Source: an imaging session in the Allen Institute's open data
# VIP interneurons in a running mouse follow the picture, and where the eye points

VIP interneurons of the visual cortex are best known for reporting that an animal is running and aroused. The mouse in this session ran for most of the hour, largely ignoring the task it had been trained on. Even while it ran, its VIP cells swung between near silence and surges that swept up most of the local population.

Two things predicted those swings beyond what running speed and pupil size could. One was which of eight familiar photographs was being flashed. One photograph held the cells at about five times the activity that another allowed, and the difference lasted through the blank gaps between flashes. The other was the position of the eye: when it rested toward one end of its range, activity doubled. The cells may act as a slow, shared gauge of how little the current view is suppressing them.

## The circuit and the experiment

VIP cells, named for the vasoactive intestinal peptide they make, are inhibitory neurons whose main targets are other inhibitory neurons, the somatostatin (SST) cells. SST cells inhibit excitatory neurons and also inhibit VIP cells in return. When VIP cells win this contest, the excitatory network is released from some of its inhibition. Other work shows that locomotion activates VIP cells (Dipoppa et al., 2018), and that they favour low-contrast stimuli while SST cells favour high contrast (Millman et al., 2020). SST and excitatory cells were not recorded here, so every statement about them below is an inference.

The recording comes from one seven-month-old male mouse whose VIP cells carried the calcium indicator GCaMP6f. It includes 34 cells in primary visual cortex (V1), 150 and 225 µm deep, and 57 in the neighbouring lateromedial area (LM), from 75 to 300 µm deep. All lay in the upper layers and were imaged together about 11 times a second. Activity is given as the percentage rise of fluorescence above a cell's quiet baseline (ΔF/F), and differences as percentage points.

A picture appeared for a quarter of a second, followed by half a second of grey. It repeated, typically for about nine seconds, and then changed; licking at the change earned water. About one flash in twenty was omitted. Five minutes of grey screen preceded and followed the task, and a 30-second film shown ten times ended the session.

The mouse had seen these pictures in 54 earlier sessions. On this day it caught 25 of 55 changes in the first quarter hour, only 42 of 302 overall, and none after minute 34 of the task. It was running for 87% of the task, with some 300 brief pauses, and averaged 25 cm/s.

## 1. The picture stream holds VIP cells down

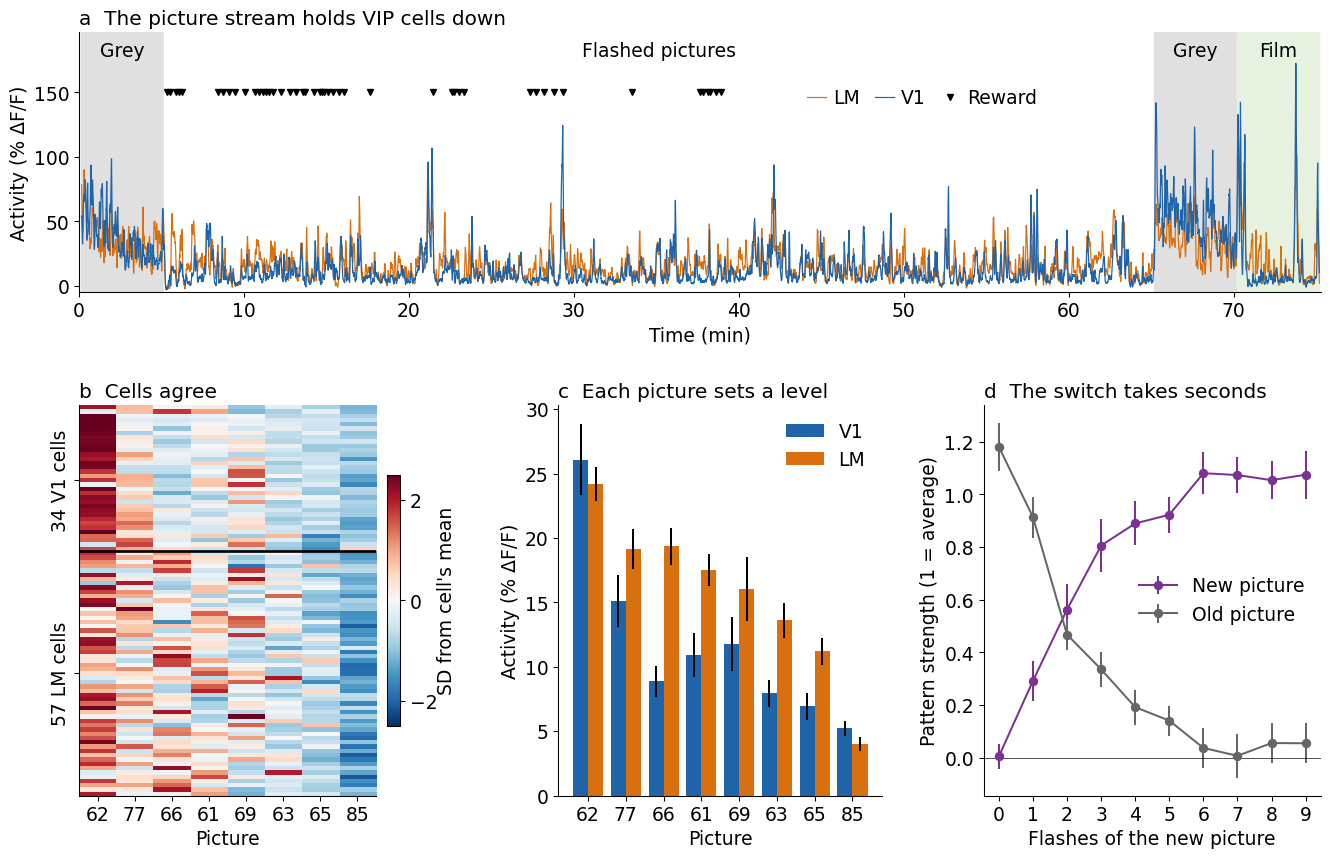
On the grey screens before and after the task, V1 cells averaged 38% and 54%. During the flashes they averaged 12% (panel a). LM cells dropped from about 35% to 16%. Of the 91 cells, 86 were more active in both grey periods than in the task, although mean speed was similar throughout, at 22 to 26 cm/s. When the flashes ended, the V1 population rebounded from 13% to about 170% in five seconds.

Running did matter. Task activity rose with speed, from 7% in both areas when the mouse stood still to 14% in V1 and 19% in LM above 35 cm/s. Locomotion seems to supply a drive that the pictures then mostly cancel.

What remained was sparse. The median cell produced 2.4 detectable calcium events a minute. Only 3% of cells had an event in an ordinary flash cycle, and the busiest tenth of cycles held 53% of all event activity. Single spikes probably escape detection, so these figures describe bursts more than firing rates.

Suppression of VIP cells by familiar pictures is established (Garrett et al., 2020), and inhibition from picture-driven SST cells is its likely source.

## 2. Each picture sets its own level, and the cells agree on it

The eight pictures were matched in mean brightness, but they were far from equivalent (panels b and c; error bars and bands in all figures are standard errors). While picture 62 was repeating, V1 cells averaged 26% and LM cells 24%. With picture 85 they averaged 5% and 4%. Even picture 62 left both populations below their average on grey.

Picture identity affected 89 of the 91 cells beyond what shuffled labels allow, or 72 if only discrete calcium events are counted. Preferences held between the two halves of the hour, with a median correlation of 0.79. Single cells were broadly tuned, scoring about 0.2 on a sparseness scale where 1 means activity for one picture only.

They also largely agreed. In V1, 30 of 34 cells were most active with picture 62. LM cells were more varied in their favourite, with 25 of 57 choosing that picture, but 43 of them were quietest with picture 85. The areas did not rank everything alike: picture 66 gave 19% in LM and only 9% in V1.

Enough individuality remained for the population to identify the picture. Once it had repeated a few times, one flash cycle sufficed to name it correctly 83% of the time in held-out stretches of the session, against 12.5% by chance. Speed, pupil and eye position together managed 15%. The contrast between pictures 62 and 85 persisted when the mouse was running with its eye centred, and it survived stronger removal of background fluorescence from surrounding tissue.

A probable explanation is that neighbouring VIP cells share inhibition from the same patch of cortex. A picture that drives that patch hard would recruit SST cells and silence all the VIP cells together, whereas a weak one would spare them. That predicts that picture 62 is low in contrast where these cells look, which remains a guess because the pictures themselves were not available.

## 3. The level outlasts the picture and does not fatigue

The picture's signature persisted while the screen was blank. Fluorescence in the last quarter second of the gap identified the preceding picture 76% of the time. Much of that could be lingering calcium, but new events arising late in the gap still gave 30%, over twice chance.

After a change, the population took several flashes to adopt the new pattern (panel d). During the first cycle it still mostly expressed the old one. The two patterns were about equal on the second flash, and the old one was gone by the sixth, some four seconds after the change.

The indicator contributes to this lag, since an isolated calcium transient took 0.4 s to fall by half. In discrete events the handover was faster: the old pattern was halved in the first cycle and gone by the fourth. The cells' own memory is therefore probably a second or two at most.

Repetition did not wear the cells out. With picture 62, V1 activity rose from about 20% on the second and third flashes to 27% on the seventh to tenth. Across the four quarters of the hour, mean activity stayed between 11% and 13% in V1 and between 15% and 17% in LM. One possible mechanism is inhibition that decays more slowly than the flashes recur, so that the cells settle at a level reflecting the last few pictures.

## 4. Activity doubles when the eye rests to one side

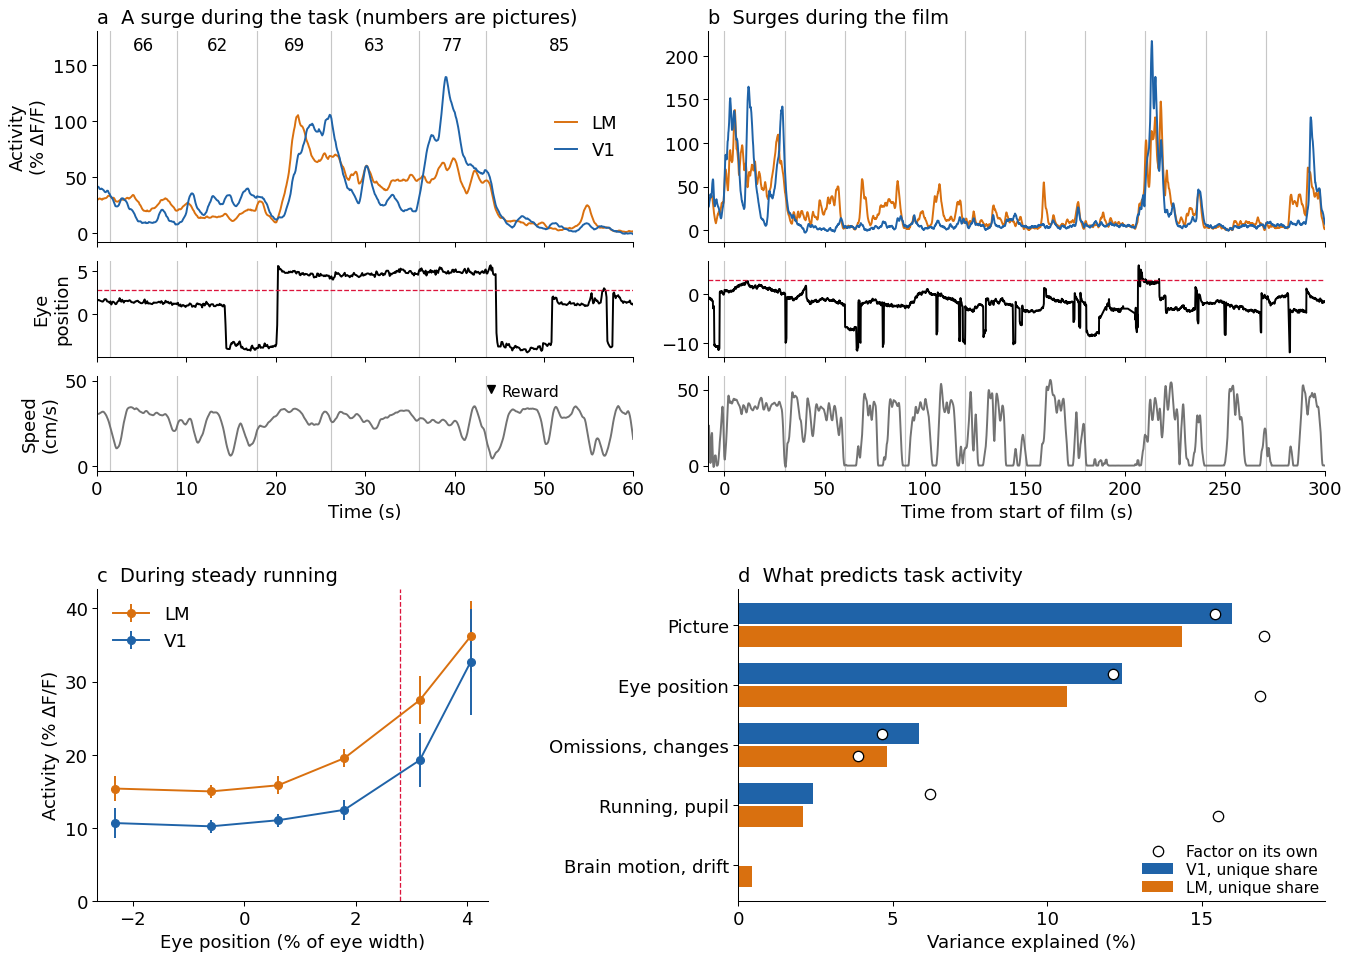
The eye held one horizontal position for seconds to minutes and then jumped. For 8% of the task it lay toward one end of its range, about 3% of the eye's width or more from its median position (dashed lines). Panel a shows the strongest example. Both populations rose after the eye moved there, with no change of picture. They collapsed 24 seconds later, when the eye left, picture 85 arrived and the mouse stopped to drink.

During steady running, this eye position raised V1 activity from 11% to 23% and LM activity from 16% to 31% (panel c). Speed differed little, at 34 against 37 cm/s. The pupil was slightly wider, but moments with an equally wide pupil, faster running and a less displaced eye gave only 13% and 18%. Of 14 separate episodes, 11 raised V1 and 10 raised LM above the level expected for the picture, although four long ones carried about 90% of the effect.

All measured factors together predicted 36% of the flash-to-flash variance of V1 activity and 43% in LM, in held-out data. The share that only the picture could explain was 16% in V1 and 14% in LM (panel d). Eye position uniquely explained 12% and 11%, whereas the same eye record shifted in time never reached 2%; half of its V1 share came from the episode in panel a. Running and pupil explained 6% and 16% on their own but only about 2% uniquely, and brain motion and drift less than 1%.

The film gave a looser example (panel b, where grey lines mark each restart). With the mouse running, V1 cells averaged 75% on the first showing and 16% on later ones, which looks like habituation. But the eye lay slightly to the same side during the first showing, though short of the far position. In the 14 seconds of later running when it returned there, mainly in the eighth showing, activity was 62%, against 11% otherwise. A surge in the tenth showing came with the eye near its median, just after a jump in that direction. Habituation and gaze cannot be separated here, but the cells had kept their ability to respond.

The simplest guess is visual. Moving the eye slides a different part of the scene, or the edge of the screen, over the cells' receptive fields and weakens the suppression. In keeping with this, the effect seemed to depend on the picture in LM, though not clearly in V1. LM rose from 14% to 56% with picture 69 and barely moved with picture 61, each over only five runs of that picture.

The alternative is that eye position betrays an internal state that pupil and speed miss; it did correlate with speed, at 0.5. Activity did not rise consistently with eye displacement on the grey screen, which favours the visual account, but the eye spent only about a second at the far position there.

## 5. Surges reach both areas, but unequally

During the task, mean activity exceeded 50% for at least a second on 24 occasions in V1 and 21 in LM. These surges typically lasted a second or two. At the peak of a typical surge, 78% of V1 cells, or 60% of LM cells, were in the top tenth of their own range.

Just over half of all surge time coincided with the displaced eye, although most individual surges occurred without it. Some followed omitted flashes. None in either area peaked during pictures 85 or 63.

The other area usually rose too, by less. LM passed the same threshold at only 5 of the 24 V1 peaks, but it typically stood at 35%, twice its average. At LM peaks, V1 typically stood at 40%, three times its average.

Ordinary fluctuations were likewise partly shared and partly local. With the picture's average effect set aside, pairs of cells correlated at 0.34 within V1, 0.20 within LM and 0.16 across areas. Within LM the correlation fell from 0.27 for near neighbours to 0.16 for the most distant pairs. The decline with distance also held for cells at different depths, and on the grey screen.

These cells thus appear to combine a common drive with a local one. Mutual inhibition between VIP and SST cells could amplify the local part, because a small VIP advantage removes inhibition from the VIP cells themselves. Shared local excitation would fit too.

## 6. Deeper cells escape suppression first

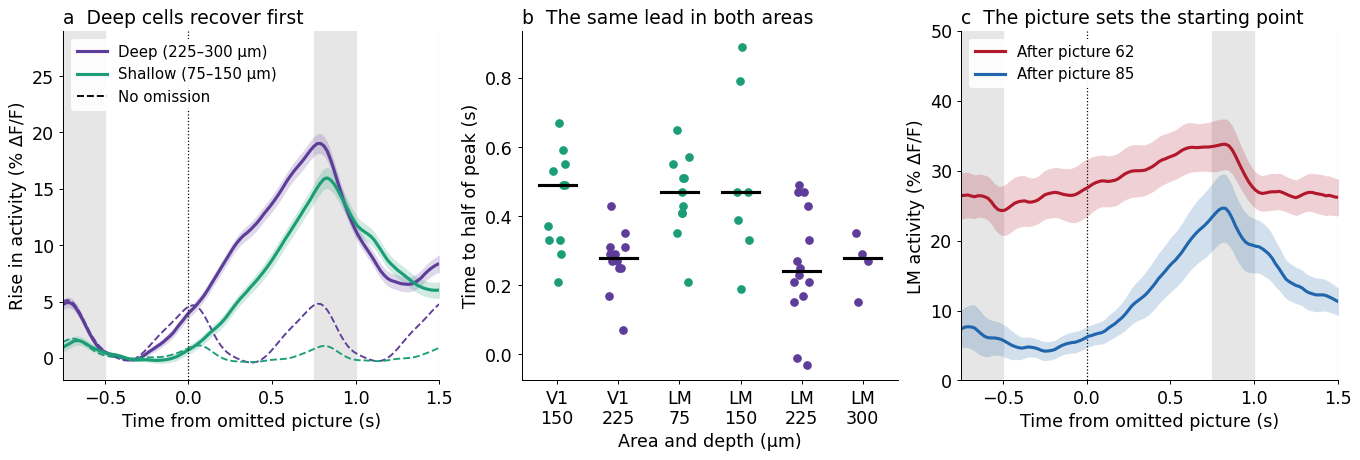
When a flash was omitted, 73 of the 91 cells climbed more than in an ordinary cycle. The population gained about 14 points, and it rose on 93% of omissions. The climb ended about 60 ms after the next picture appeared (panel a, where grey bars mark pictures). This ramp is a standard result (Garrett et al., 2020). Here its timing depended on depth.

Among clearly responding cells, the 30 lying at 225 to 300 µm reached half their peak a median 0.27 s after the missing flash was due. The 29 lying at 75 to 150 µm needed 0.47 s. The lead appeared in both areas, and all three deep planes preceded all three shallow ones (panel b).

The ordinary half-second gap was long enough for most deep cells to begin recovering. Of 37 deep cells, 31 ramped between ordinary flashes, against 20 of 54 shallow cells. Deep cells therefore tracked the rhythm of the flashes, while shallow cells responded mainly when it broke.

Calcium decayed equally fast at both depths, and the peaks differed by only 40 ms, so neither slow calcium nor a clock offset explains the whole lead. It was smaller in discrete events, however, at 40 to 80 ms. Depth was also probably tied to which of the microscope's two beams was used. A larger survey of the same dataset found no significant depth difference in the size of VIP omission responses (Najafi et al., 2025). Here deep cells gained somewhat more on average, 17 points against 13.

The ramp looks more like recovery than surprise. In deep cells it was already under way before the flash was due, and simply continued. Its starting point depended on the preceding picture: LM rose from 26% to 34% after picture 62, and from 5% to 23% after picture 85 (panel c). It grew with locomotion, reaching 16 points during running and 5 when the mouse was nearly still. It was as large after the mouse quit the task as before.

Spike recordings in the same task have led to a similar conclusion (Nitzan and Buzsáki, 2025). One result leaves room for expectation: the ramp was 11 points when another omission had occurred within five seconds, and about 15 when none had occurred for twenty. However, it started higher and reached the same peak, and adaptation could also shrink it.

## 7. A small change signal fades, and reward brings no burst

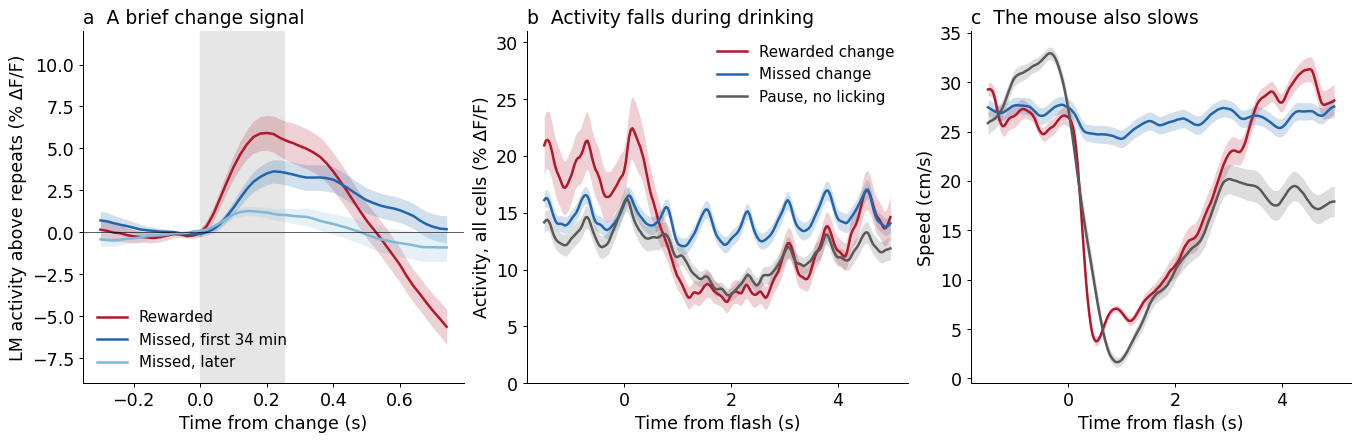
A change of picture briefly lifted about 40 of the 91 cells above their response to a repeat. The extra activity, measured 0.1 to 0.3 s after the change and before any response lick, averaged 2.7 points in LM and 1.5 in V1. A cell's change response said nothing about its omission response (correlation −0.01), which argues against a single surprise signal feeding both.

In LM the signal was 5.6 points for changes the mouse caught, 3.2 for those it missed while still working, and 1.2 for those after it quit (panel a). The decline among missed changes was significant (p = 0.02). The advantage of caught changes was uncertain once time, picture and prior state were allowed for, at 1.8 ± 1.2 points.

The mouse still saw the changes, since late in the session it slowed by 3 cm/s after them. The signal may be excitation from freshly driven excitatory neurons, strengthened by engagement, but engagement and elapsed time cannot be separated in this session.

After a rewarded change, population activity fell from 19% to 8% (panel b). Forty-seven cells fell significantly more than after a miss, and none rose significantly. This contrasts with the cortex-wide activation of VIP cells by reward reported during early learning of an auditory task (Szadai et al., 2022).

Stopping explains part of the fall. The mouse slowed sharply to drink (panel c), and 96 similar pauses without licking brought activity to 9%, but from only 14%. Slowing, the pictures involved and the high starting level together predict a fall to about 13%, so drinking may add a suppression of its own.

## What this suggests about the circuit

One working model covers most of these observations. Running keeps VIP cells under steady excitation. Each flash imposes a local suppression whose strength depends on the picture and perhaps on which part of it the eye brings into view. That suppression wears off over a second or more, first in the deeper cells. A grey screen, an omitted flash, a permissive picture and a shift of gaze would then all raise VIP activity for the same reason.

If the model is right, these cells release their patch of cortex from inhibition when the animal is moving and the local visual input is weak. This session shows the dependence on picture, eye position and depth in one mouse. Whether SST cells mirror it, and whether excitatory cells benefit, would require recording those cells alongside.

